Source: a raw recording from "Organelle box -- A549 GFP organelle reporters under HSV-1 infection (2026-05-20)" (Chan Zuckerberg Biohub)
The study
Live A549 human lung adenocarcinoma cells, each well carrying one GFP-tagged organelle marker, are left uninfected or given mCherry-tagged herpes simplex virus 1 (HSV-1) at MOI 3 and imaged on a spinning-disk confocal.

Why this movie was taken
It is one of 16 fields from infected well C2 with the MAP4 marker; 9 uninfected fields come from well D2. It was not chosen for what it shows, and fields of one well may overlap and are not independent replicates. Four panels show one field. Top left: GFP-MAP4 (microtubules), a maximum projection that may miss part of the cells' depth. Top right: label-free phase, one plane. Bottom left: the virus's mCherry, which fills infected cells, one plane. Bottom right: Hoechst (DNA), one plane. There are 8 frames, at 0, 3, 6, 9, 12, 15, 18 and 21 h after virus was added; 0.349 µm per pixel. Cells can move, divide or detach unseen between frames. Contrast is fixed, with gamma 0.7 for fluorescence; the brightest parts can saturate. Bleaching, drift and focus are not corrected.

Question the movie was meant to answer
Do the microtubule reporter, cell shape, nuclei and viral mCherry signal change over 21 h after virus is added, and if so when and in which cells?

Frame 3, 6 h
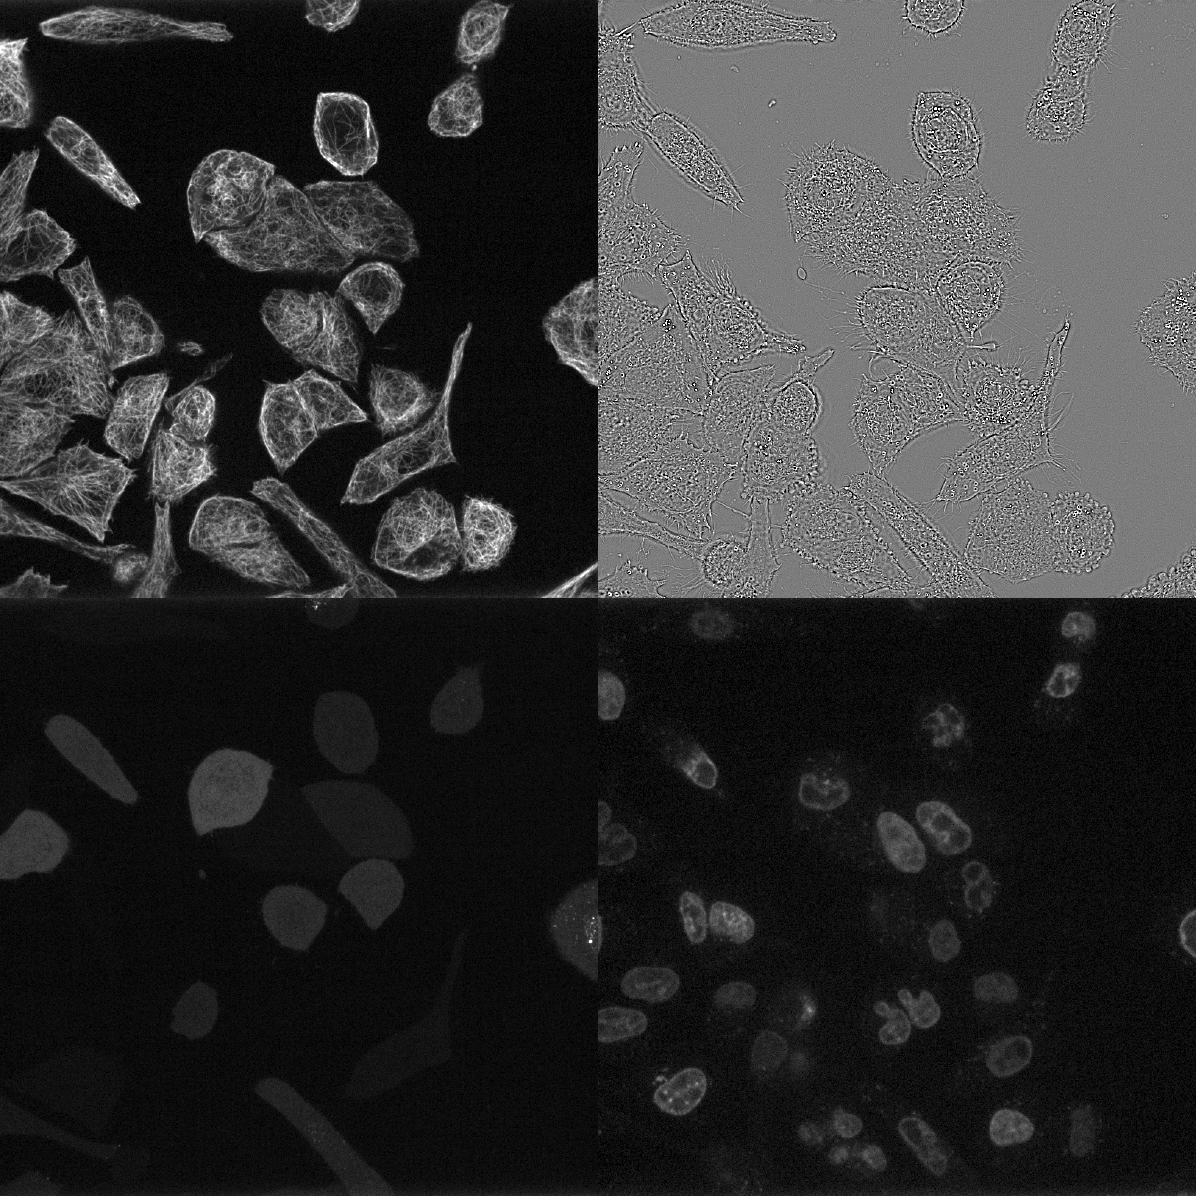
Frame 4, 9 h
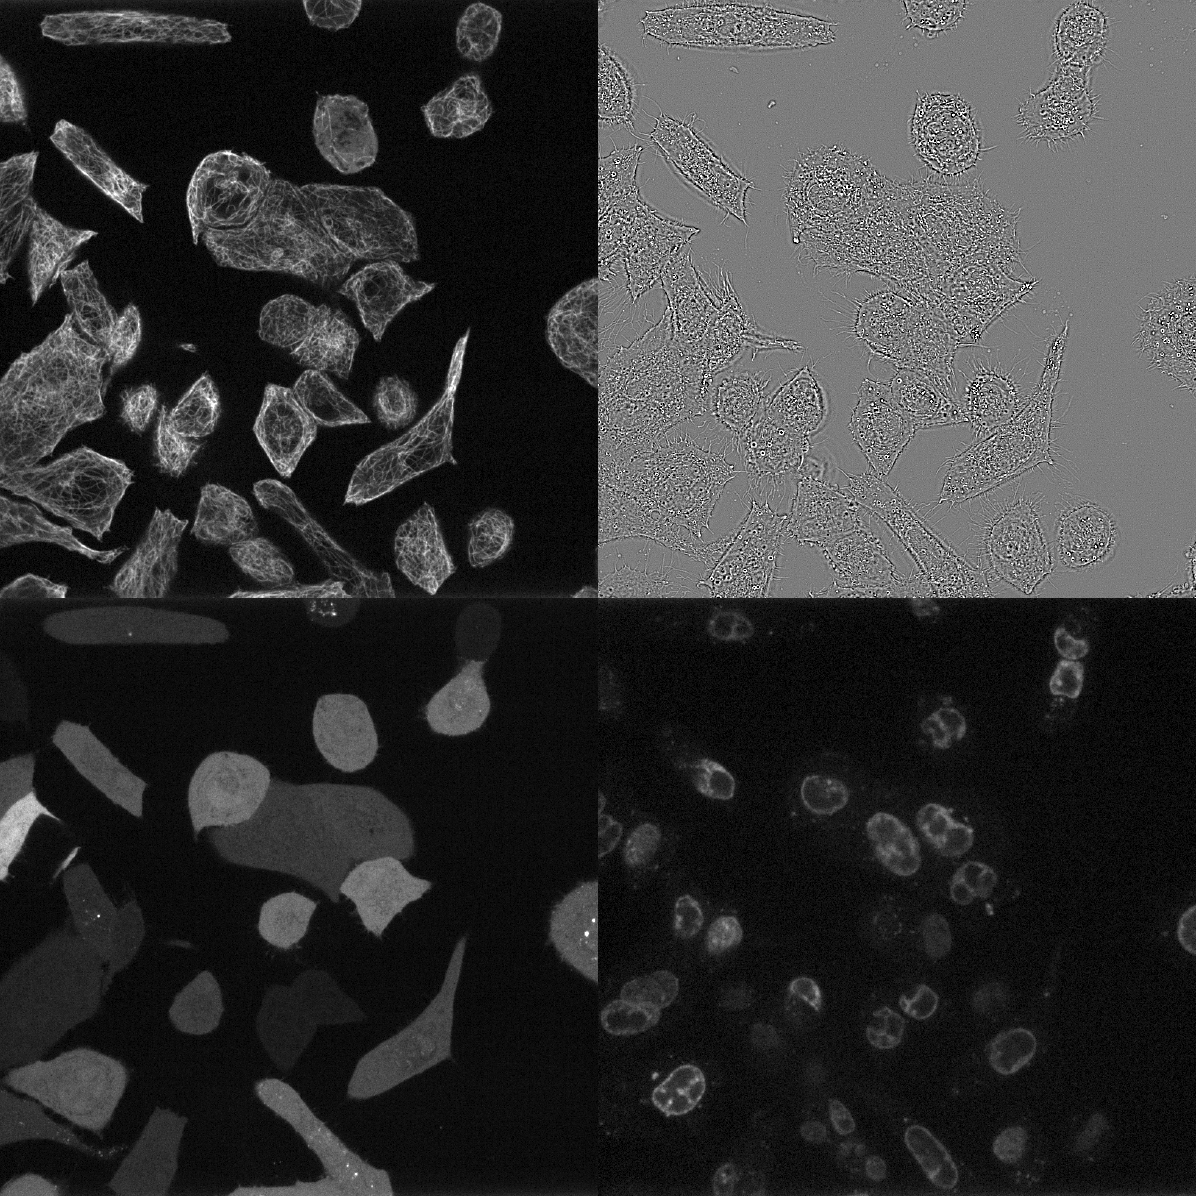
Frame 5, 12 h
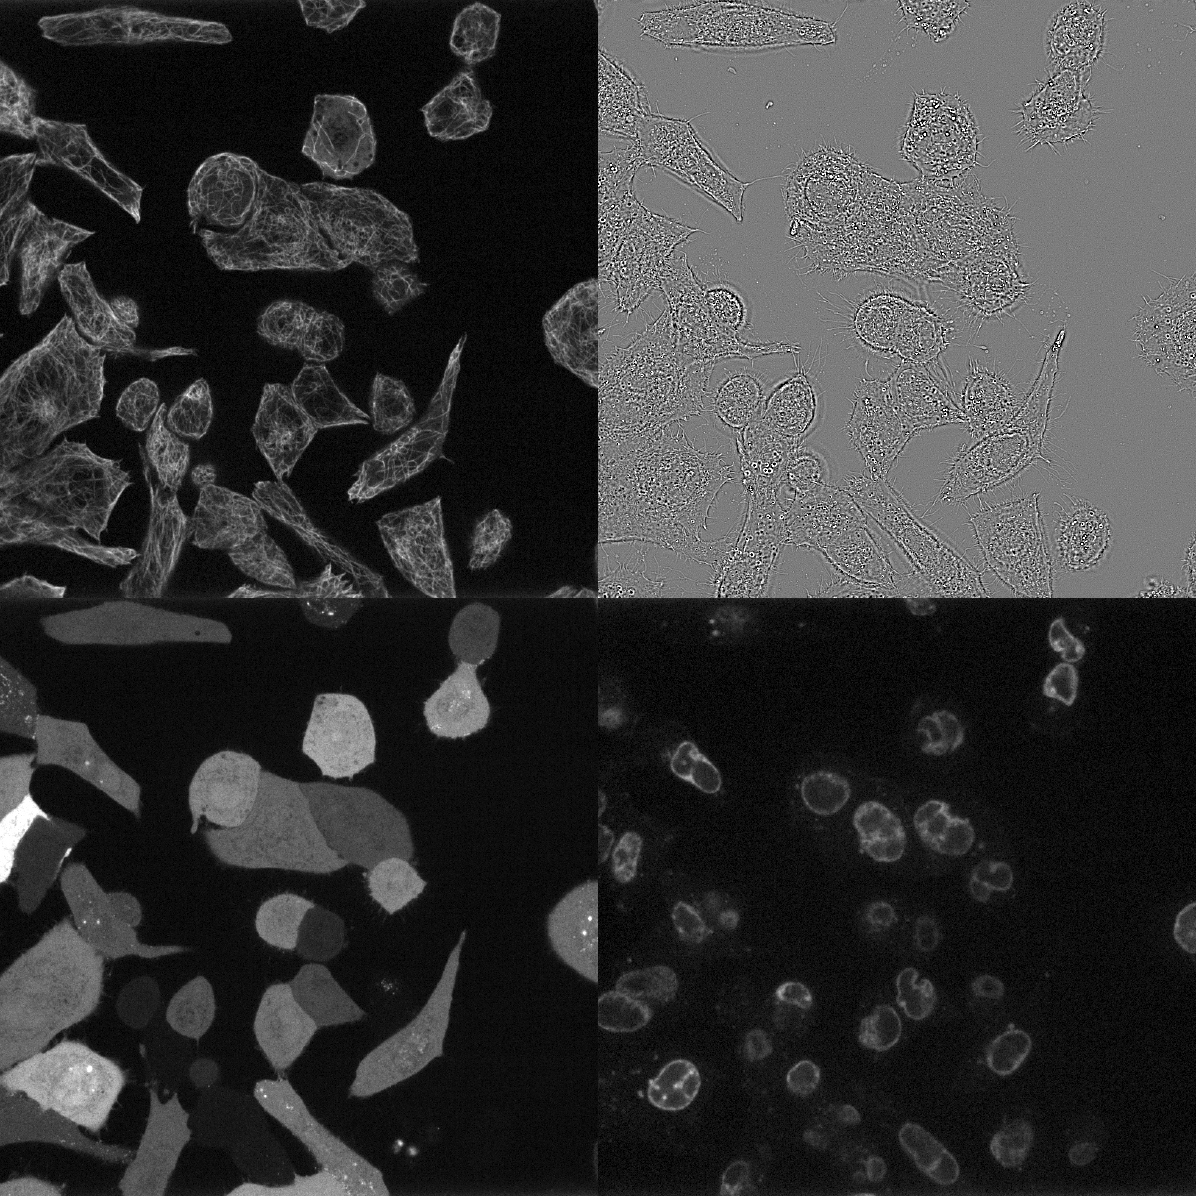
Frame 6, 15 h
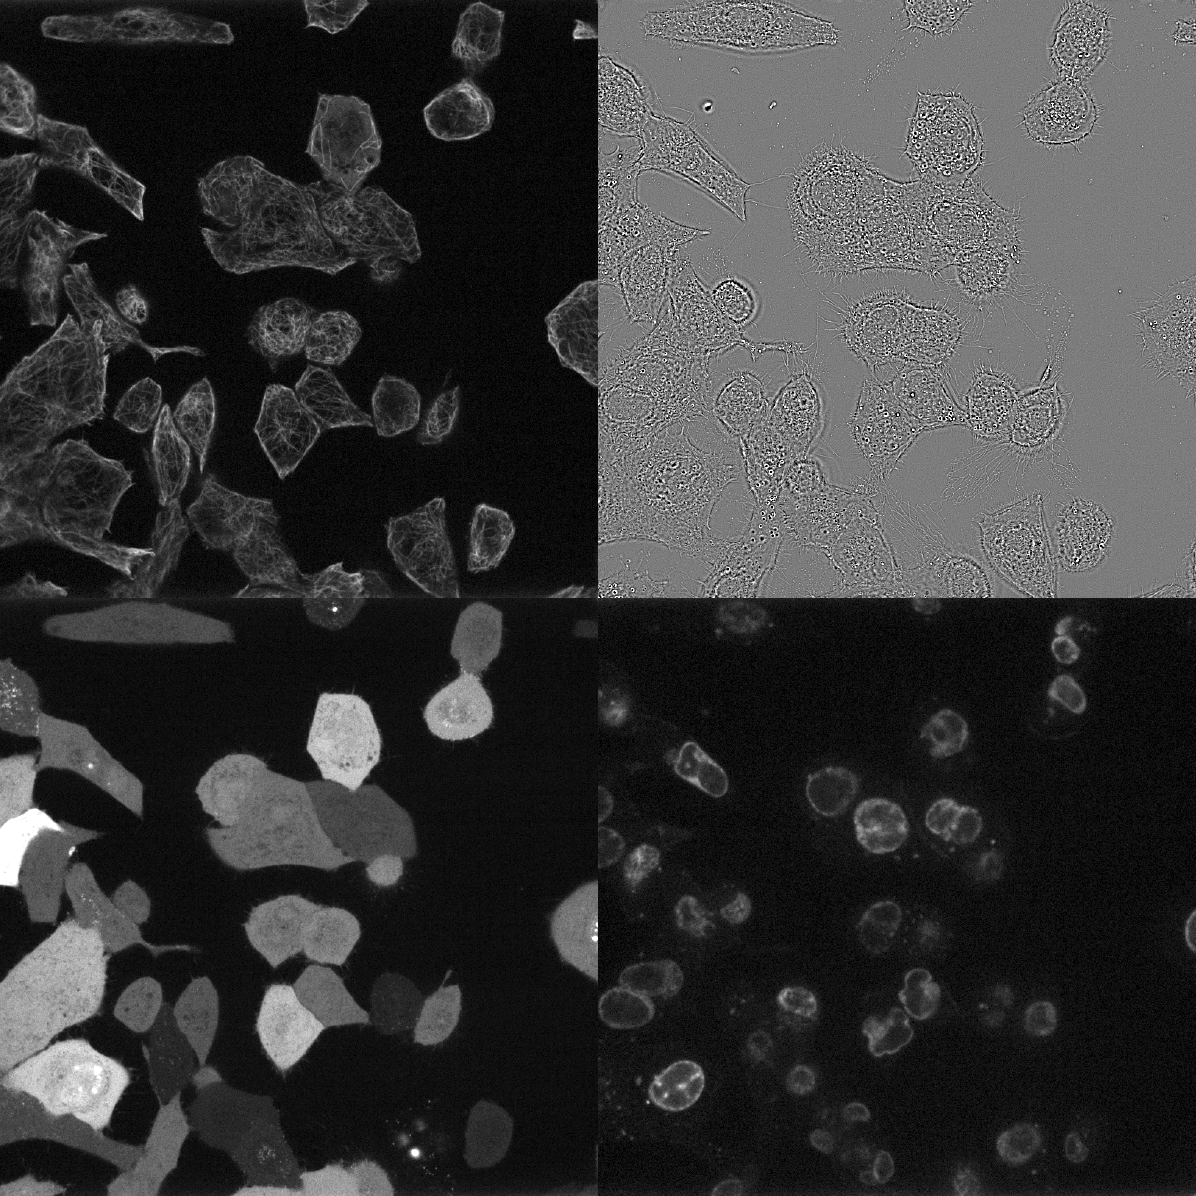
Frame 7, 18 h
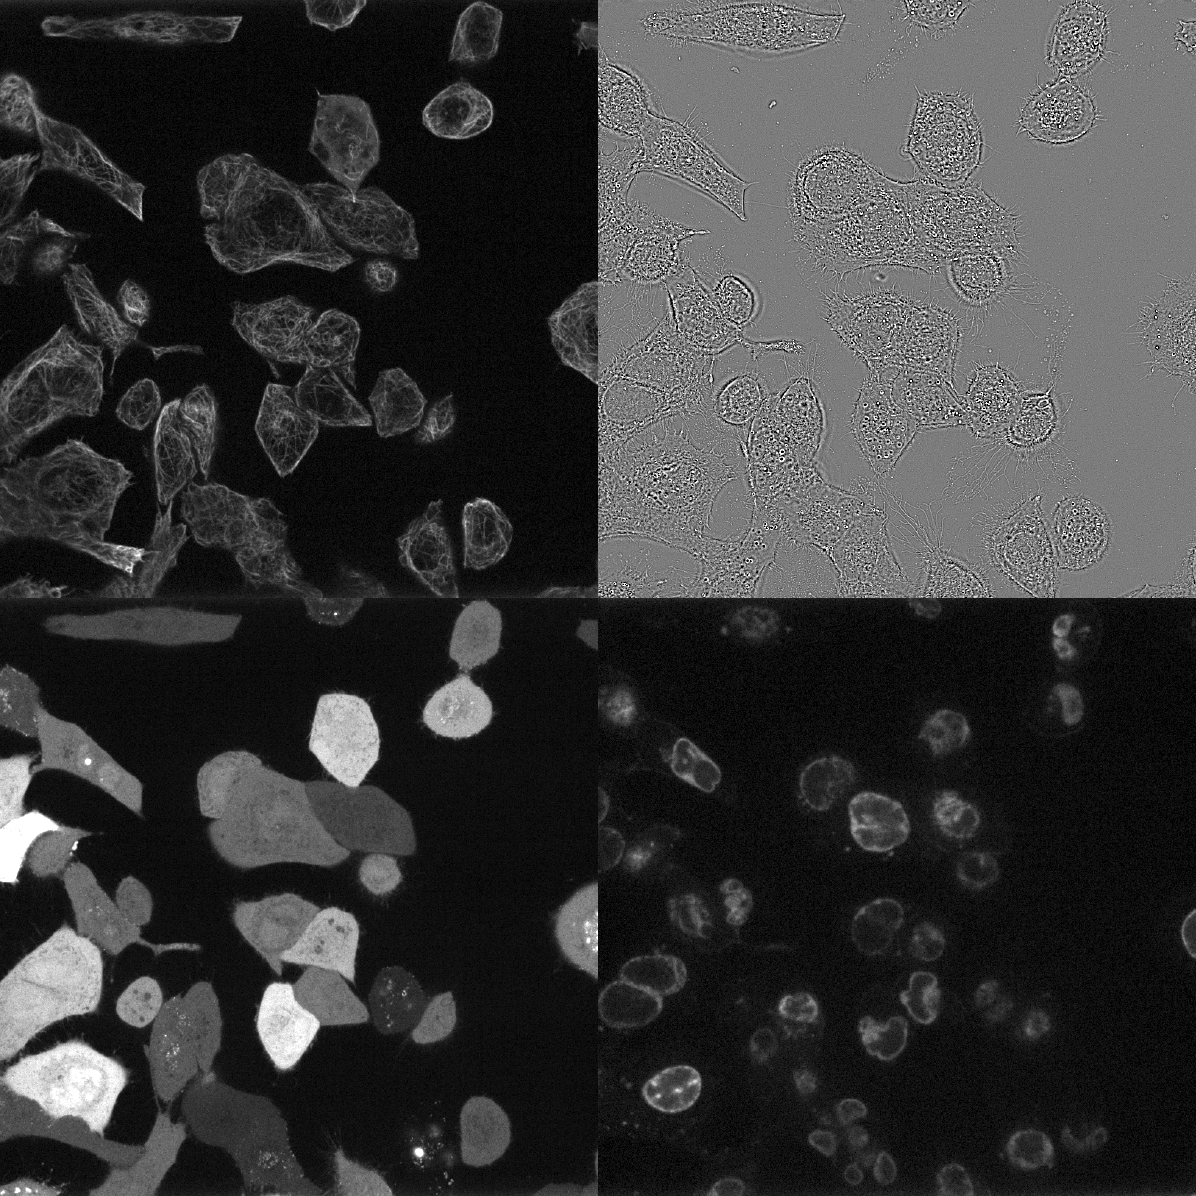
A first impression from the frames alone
Abrupt switch from rim MAP4 bundles to diffuse MAP4 in one cell, while other strongly infected cells keep filaments. Seen: heavy rim MAP4 at 6 h is replaced by diffuse GFP-MAP4 at 9 h and does not recover by 21 h. The cell stays attached and continues to gain mCherry for several frames. Other mCherry-bright cells retain filament networks. The notes report one similar switch in another infected field. Known: ICP0 dismantles microtubules in Vero cells. Inference: a threshold-like loss of microtubules, or MAP4 release by phosphorylation, occurs in a minority of cells. Continued expression implies late synthesis does not need the visible MAP4 array.

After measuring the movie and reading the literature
A few infected cells lose most MAP4 filaments
In 3 cells, one in each of 3 of the 4 herpes-infected fields examined, most of the labelled microtubule network vanished within a three-hour gap and its marker spread through the cell, while some cells making more viral reporter kept their filaments; the cause was not tested.

What could not be tested comes first. There is no tubulin channel, viral mutant, z-stack or short-interval imaging, and the two uninfected fields opened are crowded and often defocused. Cause and mechanism are therefore inference.

The event is real. At 6 h the compact cell above the central island has heavy GFP-MAP4 bundles at its edge and few filaments across a dark interior; at 9 h the interior is smooth and most filaments are gone. Rim/core falls from 2.55 to 0.88, the interior floor doubles (48 to 104) and projected GFP falls 22%. Sharp neighbours and sharp surviving filaments exclude defocus. A maximum projection may exaggerate diffuse signal, does not conserve total GFP and could miss depth, but does not easily erase edge bundles while leaving other filaments sharp. Loss is incomplete, and edge signal partly returns.

Three cells switch between 6 and 9 h, one in each of 3 of 4 infected fields. In the main field this is 1 of roughly 35 cells by eye. A fourth cell declines slowly, and two become partly diffuse, one then showing more filaments. C_2_10 has none, nor do 2 controls, weakly. All infected fields are one well.

Reporter level is not sufficient. At 9 h 13 brighter automatic segments, and at 21 h 3, have more texture than the main cell. But mCherry correlates negatively with texture (-0.19 to -0.44), and two switchers are near the 88th percentile, so a link is not excluded. Texture alone also overlaps between states. Rim bundles preceded 2 of 3 switches, yet other rim-bundled cells never switch.

Nuclei in the main and C_2_13 switchers are interphase-like, against mitosis. In C_2_13 nuclei stop excluding GFP at 18-21 h and mCherry dips slightly, so late deterioration is possible there. The main cell's mCherry rises to 18 h, then levels off.

The best explanation is loss of most microtubules, freeing MAP4 and leaving a resistant few; MAP4 release by phosphorylation is the main rival. The phenomenon is known: ICP0 bundles and dismantles microtubules in Vero cells (PMC2882321), and infected U2OS cells have fewer long filaments (PMC9262197). What may be new is only the live, uneven loss among A549 cells. 'Threshold' is not supported. 'Late synthesis does not need the array' holds only for mCherry accumulation in the cells shown; virus production was not measured.

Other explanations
Rough, overlapping judgements.
1. MAP4 released from persisting microtubules by phosphorylation, about 20%. For: only MAP4 is imaged and GFP stays abundant. Against: remaining filaments are MAP4-bright, which counts against uniform but not partial release.
2. Dying or permeabilised cell, about 5%. For: in the C_2_13 cell nuclei exclude GFP at 9-15 h but no longer at 18-21 h, and its mCherry dips 427 to 409; the main cell's GFP sum falls 833k to 546k (9-21 h), though bleaching may add. Against: attachment, retained mCherry, filopodia in the main cell.
3. Unrelated to infection (stress, light), about 5%. Against: 0 of 2 controls, but weak controls.
4. Mitosis or mitotic arrest, about 3%. Against: interphase-type nuclei with marginated chromatin, no spindle, not rounded, lasts 12 h.
5. Projection, focus or saturation artefact, about 2%. A maximum projection can overstate diffuse interior signal, does not conserve total GFP, and could miss filaments outside its depth; the outline also shrank 10%. Against: edge bundles vanish while sharp filaments and sharp neighbours remain in the same image, in 3 cells.

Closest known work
Nearest: PMC2882321 (passages opened), 'ICP0 Dismantles Microtubule Networks in Herpes Simplex Virus-Infected Cells'. Same: HSV-1 networks are bundled, then dispersed; ICP0-GFP linear arrays break up over 10-20 min in live cells. Differs: Vero cells, cycloheximide-synchronised, fixed alpha-tubulin staining, live signal is ICP0-GFP; tubulin-positive globular bodies, not visible here with MAP4; ICP0 reached the cytoplasm in over 90% of cells.

PMC9262197 (passages opened). Same: U2OS at MOI 3, compact beta-tubulin network and fewer long filaments at 16 h; cites organising-centre breakdown and regrowth from many foci. Differs: fixed cells, no MAP4, no cell followed.

PMC5850399 (passages opened): review; VP22 stabilises and hyperacetylates microtubules, a lead for surviving filaments.

PMC4352893 (abstract only): p38/MAP4 phosphorylation-dependent disassembly, endothelial cells, no herpesvirus.

Avitabile 1995: seen only as a reference, not opened.

Left as possibly new: following the loss live in single A549 cells with GFP-MAP4, and its unevenness between cells.

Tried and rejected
Patch texture maps: recover the visible switched cells, but no fixed cutoff works because controls at 0-3 h are defocused (median 0.13-0.16) and a saturated C_2_13 cell also scores low. Automatic mCherry segmentation: background fragments and merged neighbours, so not used for frequencies; even its brighter-cell comparison is approximate. Fixed discs: on target only for the main cell, the first C_2_11 cell and, from 9 h, the C_2_13 cell; the island disc lies in a changing cell group, and others drift off and were discarded. C_2_10 edge cells rejected as blur. The smooth triangular C_2_13 cell at 9-12 h is saturated and shows filaments at 15-21 h, so rejected.

